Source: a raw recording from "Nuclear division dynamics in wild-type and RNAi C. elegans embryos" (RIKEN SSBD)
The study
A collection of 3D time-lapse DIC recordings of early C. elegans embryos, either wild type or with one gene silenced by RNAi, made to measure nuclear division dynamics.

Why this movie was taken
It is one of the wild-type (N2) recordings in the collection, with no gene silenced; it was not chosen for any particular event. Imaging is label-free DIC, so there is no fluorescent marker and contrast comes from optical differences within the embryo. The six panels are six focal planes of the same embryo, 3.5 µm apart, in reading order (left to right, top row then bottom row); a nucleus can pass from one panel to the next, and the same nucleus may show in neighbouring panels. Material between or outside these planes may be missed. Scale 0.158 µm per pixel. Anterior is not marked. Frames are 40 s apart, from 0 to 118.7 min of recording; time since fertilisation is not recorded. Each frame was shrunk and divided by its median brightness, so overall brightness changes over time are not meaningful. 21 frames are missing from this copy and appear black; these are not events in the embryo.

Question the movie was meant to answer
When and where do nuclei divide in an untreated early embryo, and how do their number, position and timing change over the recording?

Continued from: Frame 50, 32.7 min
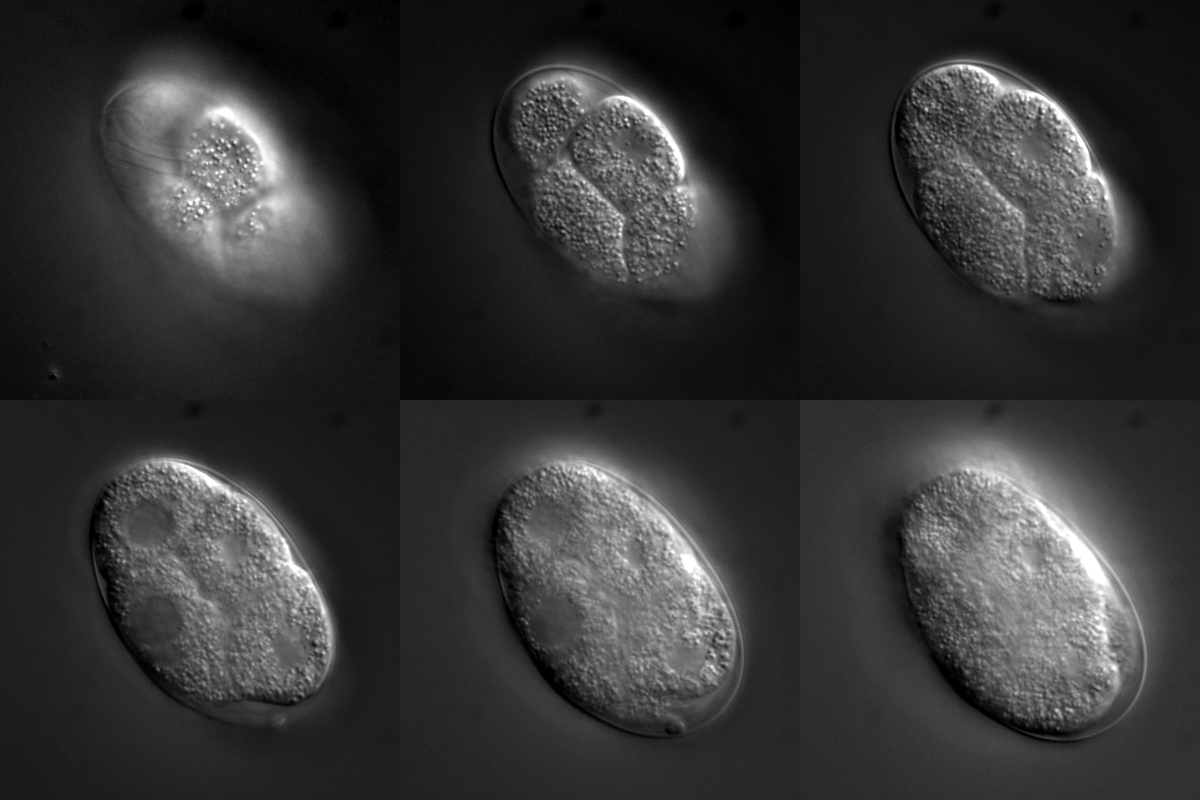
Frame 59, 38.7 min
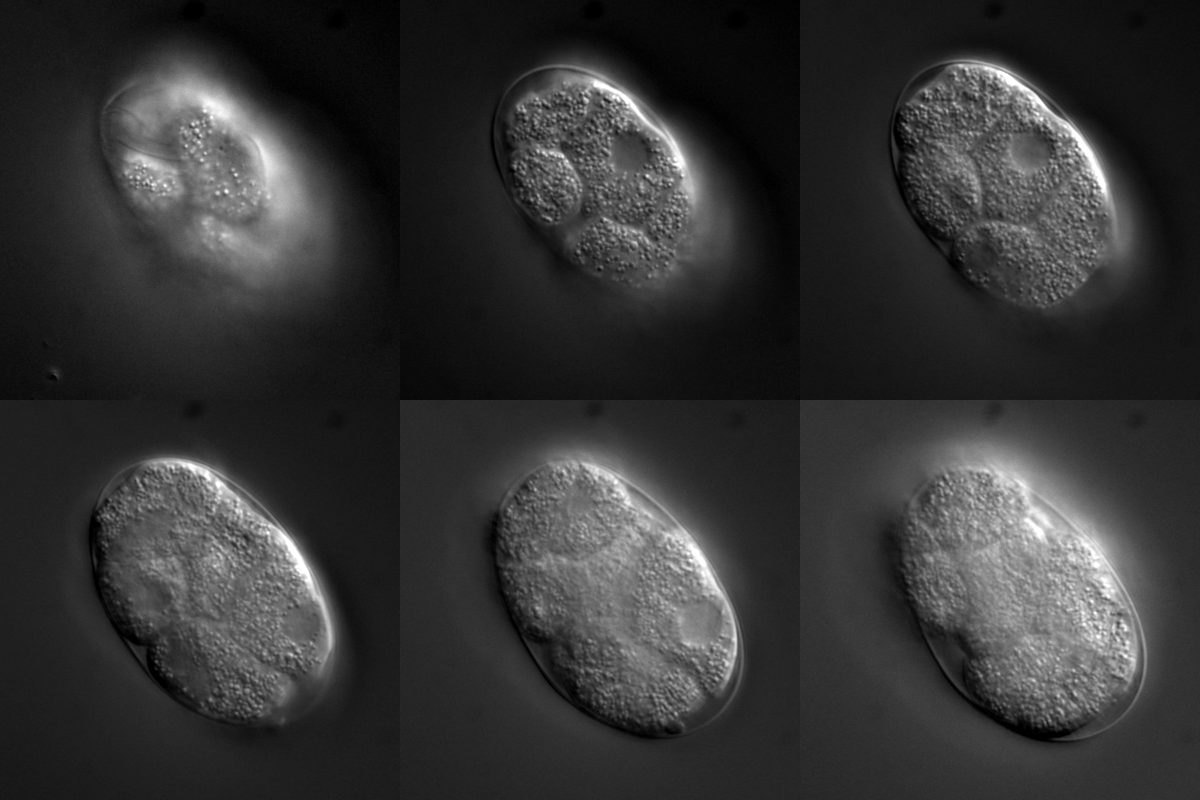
Three cells divide in turn, taking the embryo from four cells to seven. The AB daughters go first. By 34.0 min a partition in the deeper planes separates a deep anterior cell, with its own faint nucleus, from its shallower sister: ABa has divided across the focal planes. In ABp, the small clear patches give way to a defined disc by 34.7 min, larger and sharper by 38.7 min, fitting a re-formed nucleus in its shallow daughter; the deeper sister is not clearly resolved. The shallower ABa daughter also has a sharp nucleus by 36.0 min.

EMS keeps a clear disc until about 35.3 min, loses it as it elongates along the long axis, is furrowed by 36.7 min and cleaved by 37.3 min. The daughter toward ABa's descendants is probably MS and the one toward P2 probably E; both show faint clear areas by 38.7 min, perhaps re-forming nuclei. In other work, P2's Wnt and Src signals orient this spindle along the anterior-posterior axis (PMC7972452) and specify E as gut.

P2, at the posterior end, is still undivided. Its nucleus is clear until 38.0 min but has blurred by 38.7 min, so it is probably entering mitosis about two minutes behind EMS, fitting the P lineage's slower cycle.

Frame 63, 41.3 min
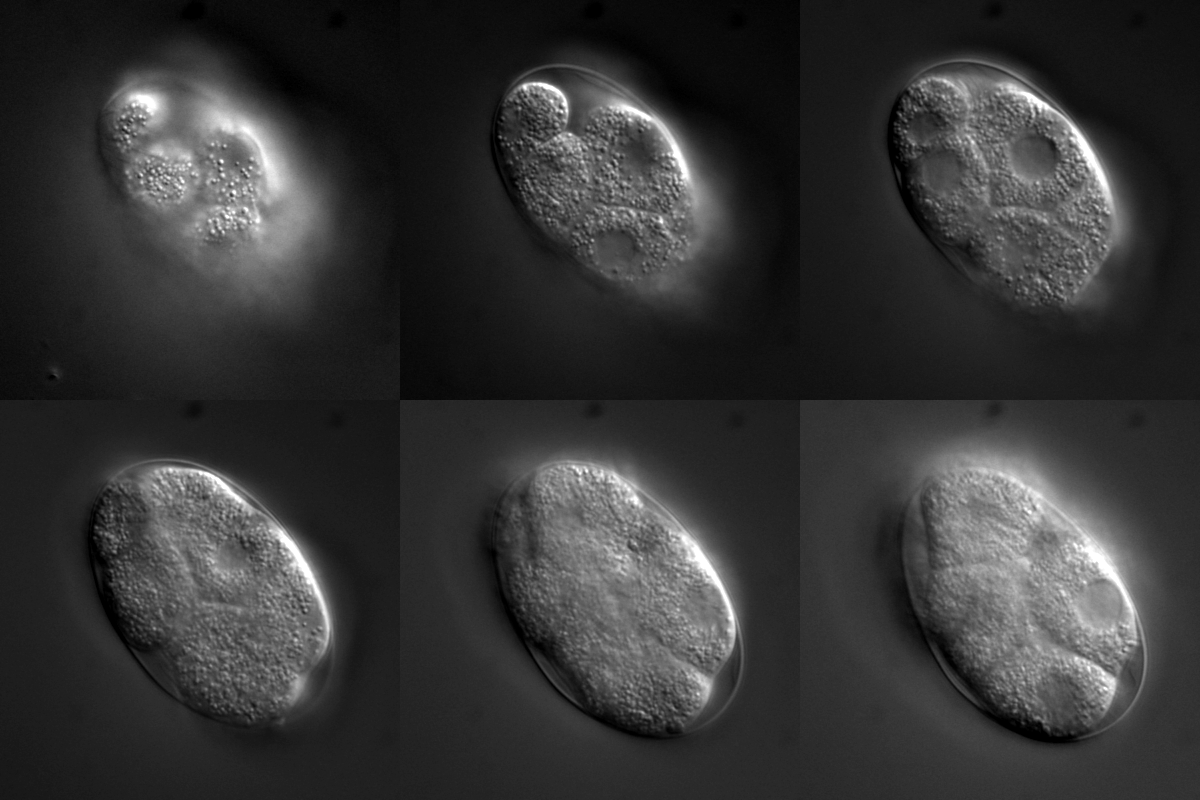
P2 divides, bringing the embryo to eight cells, while EMS's daughters rebuild their nuclei. P2's blurred nucleus is lost as a small cell rounds up and bulges shallowly from the posterior end at 39.3 min, separating by 40.0–40.7 min; a larger cell stays deep at the same end. The small one is probably P3, the germline cell, and the deeper one C. This unequal split comes about three minutes after EMS's, fitting the P lineage's lag.

MS and E had only faint clear areas at 38.7 min; both have distinct nuclei by 40.7–41.3 min, fitting envelope reassembly and chromatin decondensation.

The whole group keeps rolling about the long axis. MS's nucleus rises into a shallower plane, while the nucleus of ABa's flank daughter sinks from the fourth plane at 36.0 min to the sixth by 40.7 min, about 7 µm. EMS's descendants are thus turning toward the shallow side, which should become ventral. A separate rounded cell with a faint clear area now shows in the deepest plane at the anterior end beneath MS, probably ABa's deeper daughter. Cortical tension during cytokinesis and shifting contacts in the tight shell may drive the turning.

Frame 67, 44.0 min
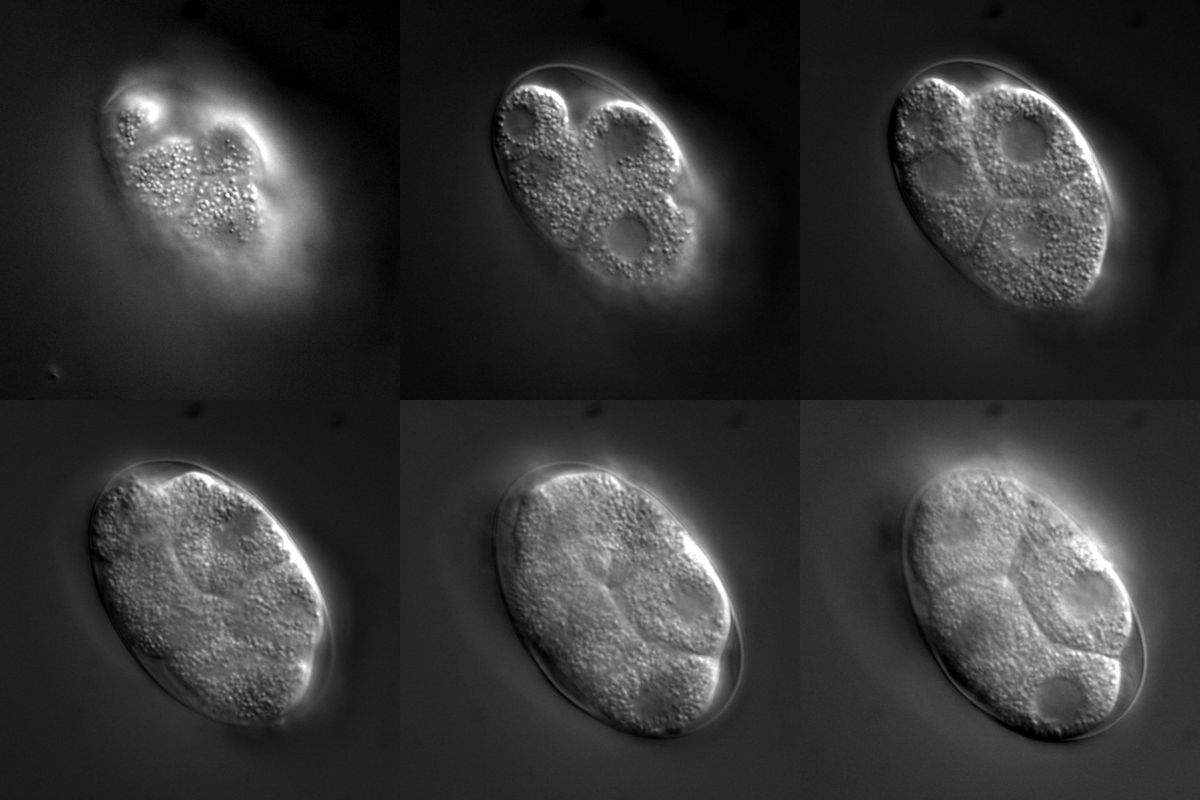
The eight-cell embryo spends this interval in interphase: no cell visibly divides while nuclei grow and cells spread against their neighbours. In the small posterior cell, P3, a faint clear area at 41.3 min becomes a sharp disc by 44.0 min and reaches a shallower plane, fitting nuclear regrowth after P2's division. In the deepest plane, ABa's deeper daughter has a faint clear area at 41.3 min and a sharp disc by 42.7–44.0 min. That cell divided earlier, so drift into focus probably contributes as much as growth. Its sister's nucleus on the flank now spans two planes.

The shallow cells close their gaps into narrow borders by 44.0 min, and a sharp three-cell junction forms deep. Cortical relaxation with cadherin adhesion is the likely cause, as in the four-cell stage. The flank notch between ABp's shallow daughter and MS persists, so compaction is uneven.

Four cells lie shallow (P3, E, MS and an ABp daughter) and four deep (C, both ABa daughters and probably the other ABp daughter), which accounts for eight.

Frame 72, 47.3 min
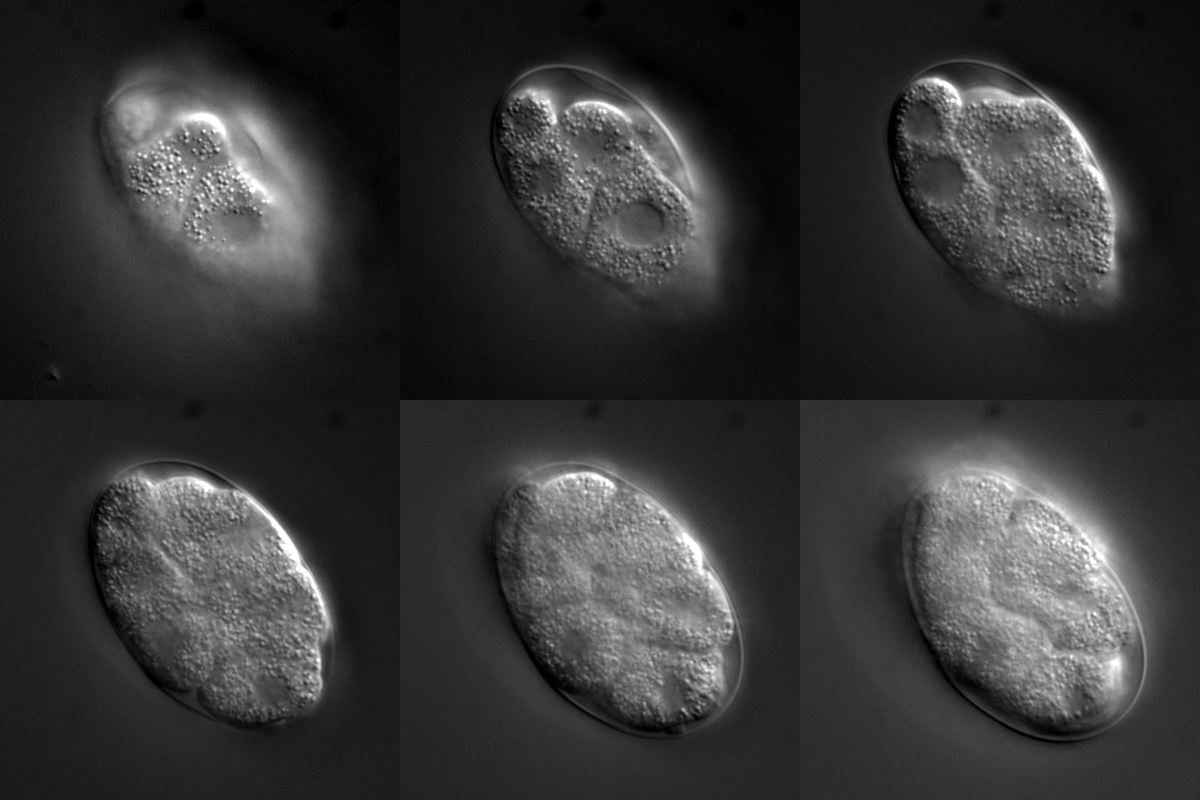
The AB descendants enter mitosis almost together while the other lineages stay in interphase. ABp's shallow daughter keeps a sharp nucleus at 45.3 min. Its disc blurs by 46.0–46.7 min and is gone by 47.3 min, and ABa's flank daughter fades on nearly the same schedule, so rolling alone is unlikely. ABa's deeper daughter also blurs from about 46.7 min, and a cleft opens beside it by 47.3 min. Envelope breakdown and spindle assembly in at least three of the four AB cells would explain this. The near-synchrony fits the shared AB clock, and the round follows the previous one by about 14 min. By 47.3 min the shallow cell has drawn away from the shell on its flank, and borders around the flank cell bend and blur, perhaps from spindle elongation; no completed partition is visible.

MS's nucleus persists and reaches the shallowest plane, while ABa's deeper nucleus had also moved up a plane, fitting some further roll.

At the posterior end E and P3 keep clear nuclei, as expected for the slower endoderm and germline cycles.

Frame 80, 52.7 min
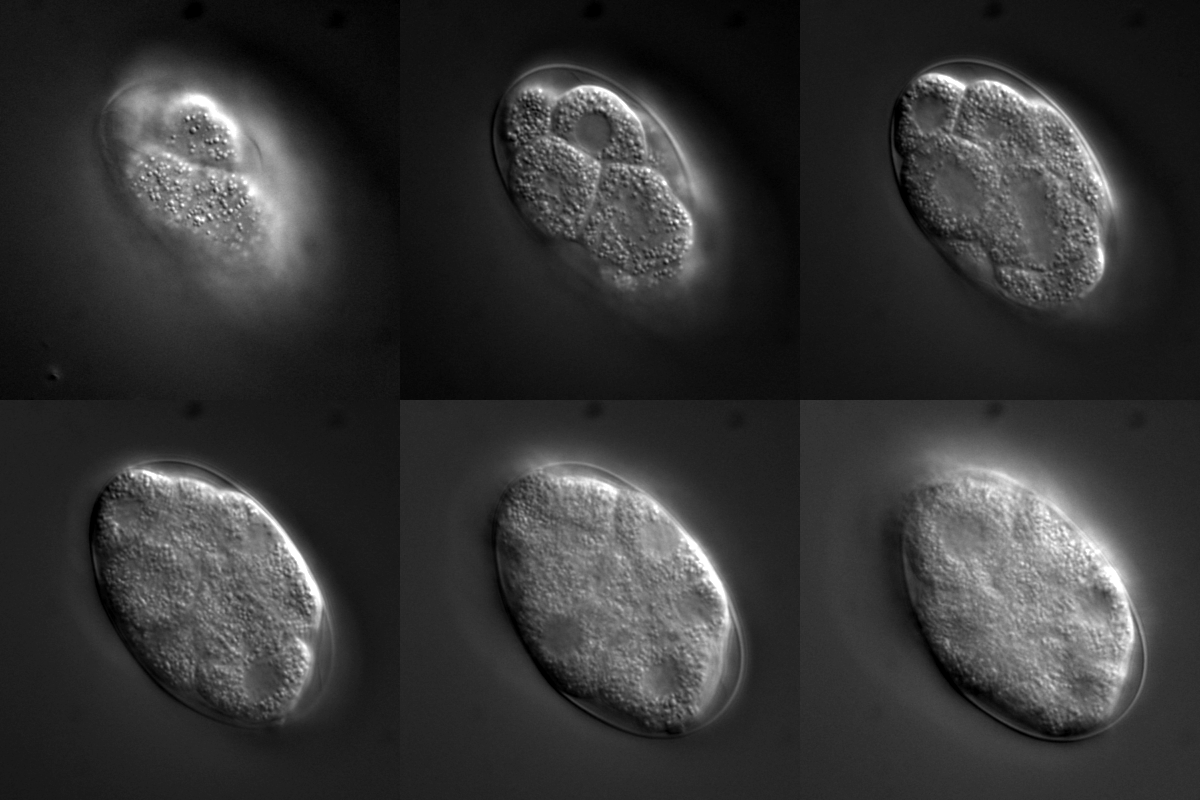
The AB cells dividing at 47.3 min finish, and MS and E follow them into mitosis. ABp's shallow daughter furrows from its outer flank by 48.0 min and is split by about 49.3 min. By 52.7 min its rounded product holds a sharp new nucleus, and more nuclear discs lie deep along both flanks, fitting re-formation after a round in all four AB cells. I cannot match each deep nucleus to its parent, but eight AB cells would bring the embryo to twelve.

The two large shallow neighbours, MS toward the anterior and E beside the small posterior cell, keep broad discs until 50.7–52.0 min. Both lose their sharp edges by 52.7 min. MS now contains an elongated clear zone along the embryo's long axis, probably a spindle; neither cell has a visible furrow. They enter mitosis about 16 min after EMS divided and 5–6 min behind the AB cells, MS slightly ahead of E.

The small posterior cell still keeps its nucleus, as expected for P3, the slowest cycling of these cells.

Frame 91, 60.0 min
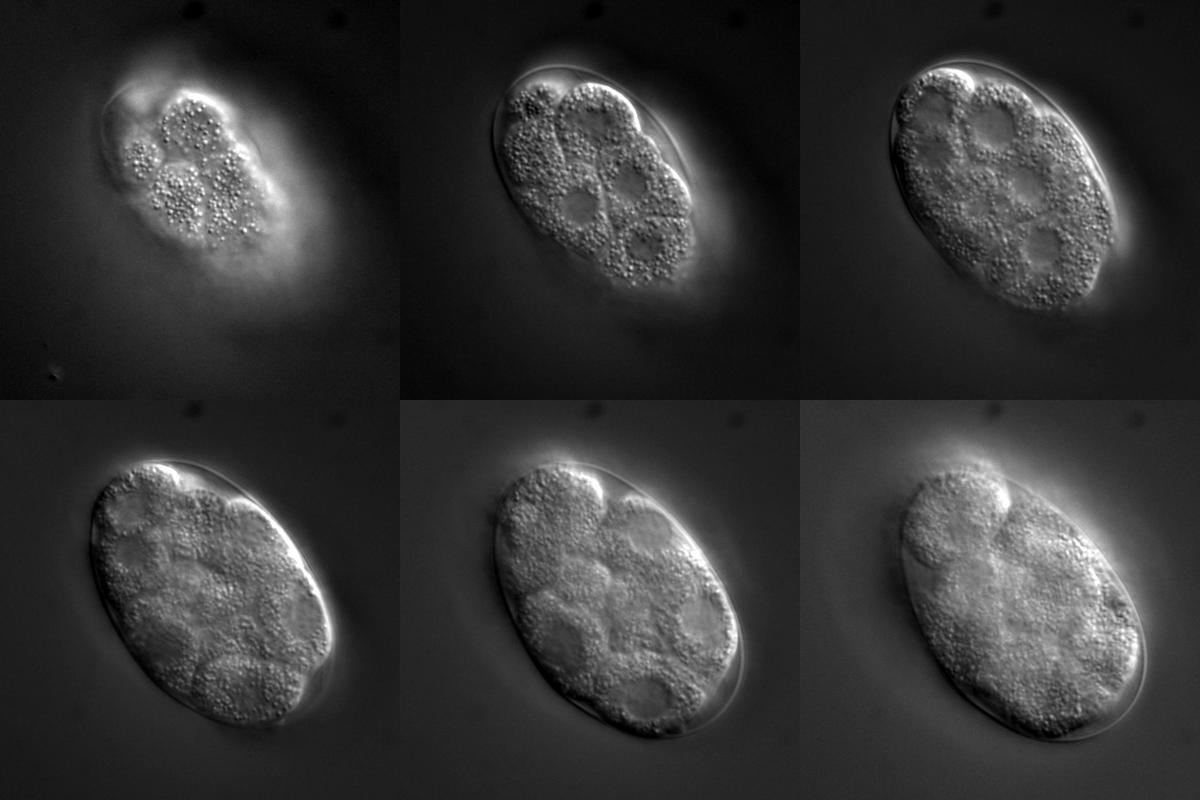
MS and then E complete mitosis within about 1.5 min of each other, adding two cells. MS, farther from the small posterior cell, splits first, into two rounded daughters by 54.0 min. E is then still elongated, and by 55.3 min it has divided too, both roughly along the embryo's long axis. All four daughters hold distinct nuclear discs by 60.0 min, fitting envelope reassembly and chromatin decondensation. Their deep clefts also narrow as the cells spread back together, probably as cortical tension falls.

In other work MS slightly leads E, so this order supports the identities given to the two cells. E lies beside the small posterior cell, P3, which keeps its nucleus.

The deep flank nuclei enlarge and sharpen, fitting interphase in AB descendants. If all AB cells divided last round, the embryo holds about 14 cells. A deep cell at the posterior end, probably C, rounds up behind a deepening notch, as if preparing to divide; no division there is resolved.

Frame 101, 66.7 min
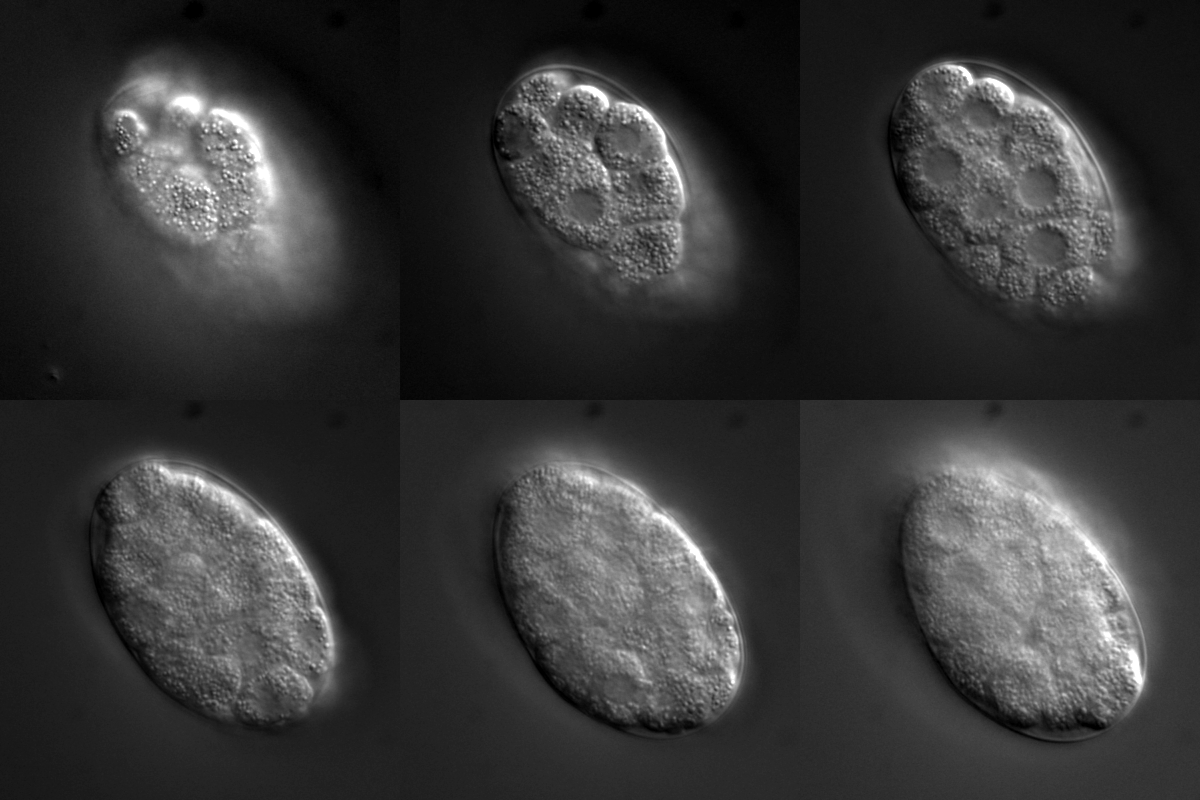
The AB descendants go through another nearly synchronous mitosis while the MS and E daughters stay in interphase. The broad deep nuclei along both flanks and toward the anterior end fade between about 61.3 and 63.3 min, probably as their envelopes break down. By 64.7 min smaller, rounded cells scallop the embryo's edge, fitting cytokinesis. This comes about 16 min after the previous AB round. By 66.7 min small, faint discs suggest nuclear re-formation, and some clefts relax.

P3 probably divides at almost the same time. Its nucleus is clear until 62.7 min and lost by 64.0 min, when two small rounded cells replace it at the posterior end; the shallower one shows a small new disc by 66.7 min. These would be D and the germline founder P4.

The nuclei of both presumed MS daughters and both presumed E daughters remain clear throughout, fitting their slower cycles.

The deep notch at the posterior end closes by 62.0 min, with faint discs beside it; this may be C finishing division. If all eight AB cells and C divided, the embryo holds about 24 cells, but I cannot count every deep daughter. In other work gastrulation begins at 26 cells (PMC3583717), though no cell is clearly internalising yet.

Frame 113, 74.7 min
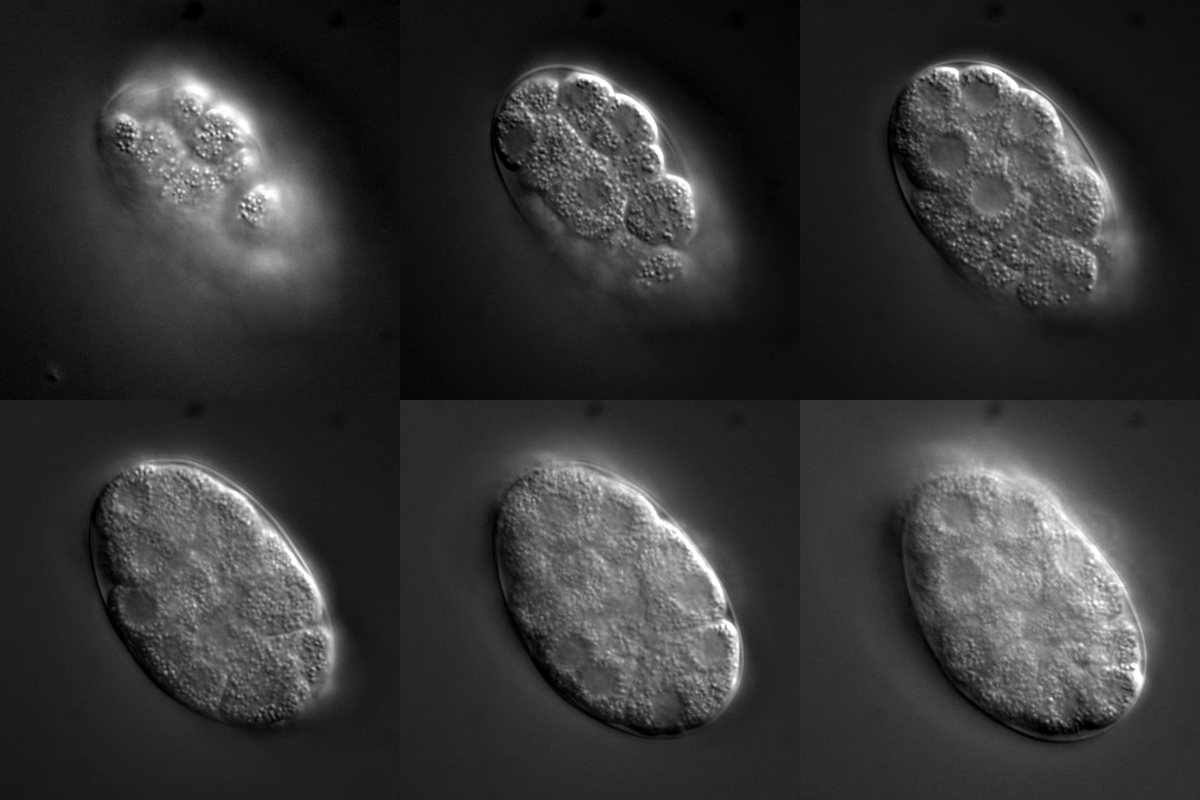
The presumed MS daughters enter mitosis while their presumed E neighbours stay in interphase. The two broad nuclei toward the anterior end remain visible until about 72.0 min, then fade by 73.4–74.7 min. One of their cells first elongates, and by 74.7 min large rounded cells separated by deep clefts bulge at that flank, so cytokinesis may be under way, though I cannot count the daughters. This comes about 20 min after MS divided and fits lineage-shared timing.

The central, presumed E daughter keeps a sharp nucleus that becomes clearest one plane deeper, while its surface cap fades in the shallowest plane. This could be early gastrulation: in other work, Ea and Ep have an extended cycle (PMC4152275) and internalise on the ventral side, with myosin accumulating at their apical surfaces as neighbours close over them (PMC3583717). Rolling could also contribute.

Two shallow cells beside it separate at a deepening crease by 70.7 min, either by division or by rounding apart. Among presumed AB descendants, sharper deep discs indicate nuclear regrowth.

